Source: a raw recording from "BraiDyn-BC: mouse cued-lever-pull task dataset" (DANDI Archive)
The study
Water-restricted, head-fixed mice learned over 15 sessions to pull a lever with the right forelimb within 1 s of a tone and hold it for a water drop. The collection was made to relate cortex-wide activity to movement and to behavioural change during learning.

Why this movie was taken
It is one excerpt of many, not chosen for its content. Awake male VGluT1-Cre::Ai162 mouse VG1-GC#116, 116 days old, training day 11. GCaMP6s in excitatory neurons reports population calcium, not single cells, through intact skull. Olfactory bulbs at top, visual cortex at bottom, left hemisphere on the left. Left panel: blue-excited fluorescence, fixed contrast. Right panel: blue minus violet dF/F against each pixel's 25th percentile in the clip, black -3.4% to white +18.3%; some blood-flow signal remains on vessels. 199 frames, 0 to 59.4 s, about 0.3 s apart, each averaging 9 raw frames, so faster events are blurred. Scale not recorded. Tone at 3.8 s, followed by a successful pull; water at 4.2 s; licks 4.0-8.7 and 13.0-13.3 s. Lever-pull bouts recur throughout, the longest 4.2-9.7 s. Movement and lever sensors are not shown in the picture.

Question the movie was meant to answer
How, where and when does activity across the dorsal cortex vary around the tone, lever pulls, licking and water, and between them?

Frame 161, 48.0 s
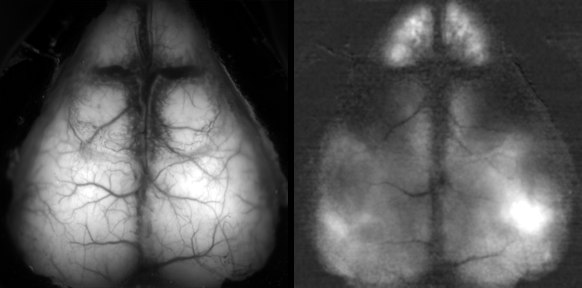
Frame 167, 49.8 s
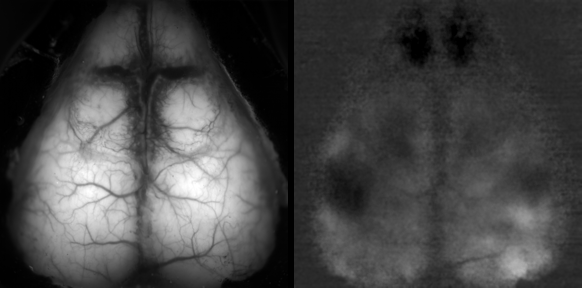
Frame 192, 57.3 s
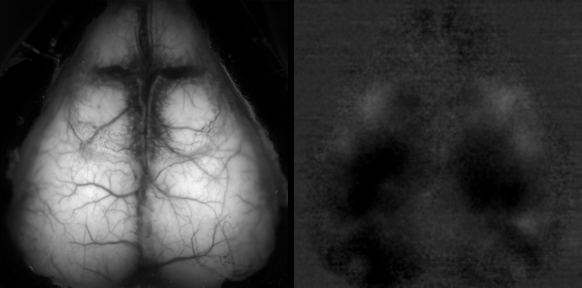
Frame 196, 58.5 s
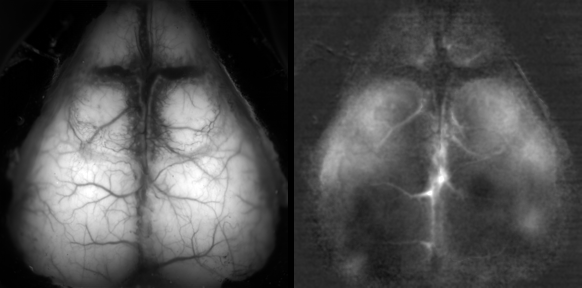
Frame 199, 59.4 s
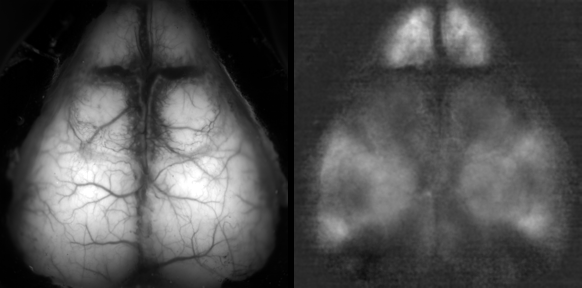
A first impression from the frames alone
Compact, mirror-symmetric limb-trunk silencing while anterolateral frontal cortex ramps before an uncued pull. Frames: limb-trunk cortex is far below baseline on both sides at 57.3 s. By 57.6 s the troughs are two compact, nearly matching, well-edged patches at the display floor, while anterolateral frontal cortex grows on both sides and the pull starts at 58.4 s. The troughs fit the territory that is active after pulls (for example 59.4 s). Established: sensory cortex can be gated around movement, and frontal areas can ramp before action. Inference: the pattern could be preparatory inhibition or withdrawal of limb input during stillness. Delayed blood flow after the 55.8-56.0 s pull is the main rival, although it should not sharpen at the border of one map while frontal calcium climbs.

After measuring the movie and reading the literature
Limb cortex dips between pulls, frontal cortex rises
Between two lever pulls, the limb areas on both sides of a mouse's cortex dipped in calcium signal while a frontal patch brightened; blood flow does not explain it, but because the mouse pulled every few seconds, seven such episodes in three movies cannot show whether it belongs to the end of one pull or the preparation of the next.

The picture is real. After a short pull at 55.8-56.0 s, limb-trunk cortex on both sides is active, then drops to the lowest level of the clip by 57.6-57.9 s while an anterolateral frontal patch brightens on both sides; a pull follows at 58.4 s. Because the corrected panel is clipped at the trough, I rebuilt the blue channel from the left panel. The limb ROIs reach about -4 to -5% against the clip's lower quartile, and the frontal patch rises from 0.4 to 3.8% before the pull. Violet is near zero where it can be read and cannot be below about -1.2% where clipped, so blood flow is not the cause. Averaging nine frames or choosing this minute could not create it, though frame 195 already contains the pull and the sharp borders are partly the display floor.

Its meaning is not settled. The mouse pulls every few seconds, so any dip after one pull is also a dip before another. The limb dip alone leans towards the pull just ended: in gaps of 3 s or more in this mouse the minimum came within 2 s of that pull in 10 of 11, against 5 of 11 within 2 s of the next, and in 11 of 17 deep-dip gaps the next pull was over a second away. On day 8 nearly the same map (r = 0.80), frontal rise included, appeared 1.2 s after a pull in a still animal, with no pull for another 3.4 s.

Other measurements go against that reading. The full pattern, limb low with frontal high, occurred seven times in this mouse's three movies: six began 1-2.5 s after a pull (p 0.016), but five also ended within a second of the next (p 0.03). The preference for the earlier pull is borderline by bootstrap and shift null in this mouse and not shown in the other three. I therefore give a post-movement low about 50%, preparation 25% and a behavioural state 18%. Loss of limb input, inhibition and posture are untested, and "silencing" is too strong. The claim covers one mouse; the joint pattern in the others is looser.

The source paper does not describe this dip in its text. Mitelut et al. report limb-cortex oscillations around self-initiated lever pulls, partly enforced by recent pulls, and a negative phase before isolated ones. Esmaeili et al. show orofacial suppression beside ALM excitation in a cued task. What is left as new is a vivid single-event map, checked against violet. Isolated uncued pulls with video would decide its role.

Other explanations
1. Preparation of the next pull, with limb gating and frontal build-up (about 25%, raised from 12% after the check). For: joint episodes ended within 1 s of the next pull in 5 of 7; this event has the deepest dip and largest frontal build-up. Against: 1 of 7 had no pull for 3.4 s; limb <= -1.5% with frontal >= 1.5% at 0.8 s before onset in only 1 of 40 eligible pulls; frontal signal rose in the last second before 18 of 38 pulls in this mouse (7/14, 6/14, 5/10). The 1-of-40 figure uses one fixed lag and a stricter cut, so it is less damaging than it looks.
2. State, posture or orofacial behaviour opposing limb and frontal activity (about 18%). For: the pattern comes with visual, retrosplenial or bulb changes in some cases. Against: non-random timing around pulls. Needs video and pupil.
3. Delayed blood flow (about 4%). Against: blue falls without a violet fall; bound about -1.2% in clipped pixels. Violet rises only in frame 195.
4. Motion, display or baseline artefact (about 3%). Clipping sharpens edges and the percentile sets zero, but neighbouring areas change in opposite directions in unclipped blue.

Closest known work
PMC9671502 (Mitelut et al., eLife 2022; opened), the nearest. SAME: mouse widefield GCaMP, self-initiated lever pulls; limb cortex most informative about upcoming pulls; limb-cortex oscillations "likely enforced by repetitive and stereotyped recent lever pulls"; after a 15 s lockout a single negative phase starting about 5 s before rewarded pulls. This ambiguity between last and next pull is the one met here. DIFFERS: averages and decoding, no haemodynamic correction; passages read do not describe a compact bilateral limb dip with an anterolateral rise. LEFT AS NEW: that single-event map, with a violet check, in one mouse.
PMC8285666 (Esmaeili et al., Neuron 2021; opened). SAME: sensorimotor suppression beside frontal excitation including ALM, with spikes. DIFFERS: whisker-cued, orofacial, fast, tied to withholding licks.
PMC12307678 (source; opened): pull-aligned activity only.
PMC13089743 and PMC8786310: abstracts only; somatosensory drive of motor cortex during limb movement; human S1 deactivation during planning.

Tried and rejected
Rejected: blood flow; edge sharpness as evidence, since it is partly clipping.
Withdrawn from my first draft: that the dip is clearly tied to the previous pull rather than the next. The direct comparison is borderline in this mouse and absent in the others.
Not supported: consistent frontal ramp before pulls (18 of 38); limb below zero on average just before pulls in this mouse (onset averages near 0); depth set by the preceding peak.
Could raw-data handling produce it? Nine-frame averaging blurs onsets by 0.3 s and puts the pull inside frame 195, but cannot make a 0.9 s bilateral dip. Subtraction is excluded by the blue-only result. The one-minute excerpt and percentile set zero and limit counts. ROIs were placed on this event, then reused on the other days despite 2-5 px shifts (radius 12 px); thresholds were chosen after seeing the data and several tests were run without correction.
In rec_16131144 and rec_16131021 limb and frontal signals mostly move together, so they test the pattern weakly. Searches for the joint pattern found only related cases.

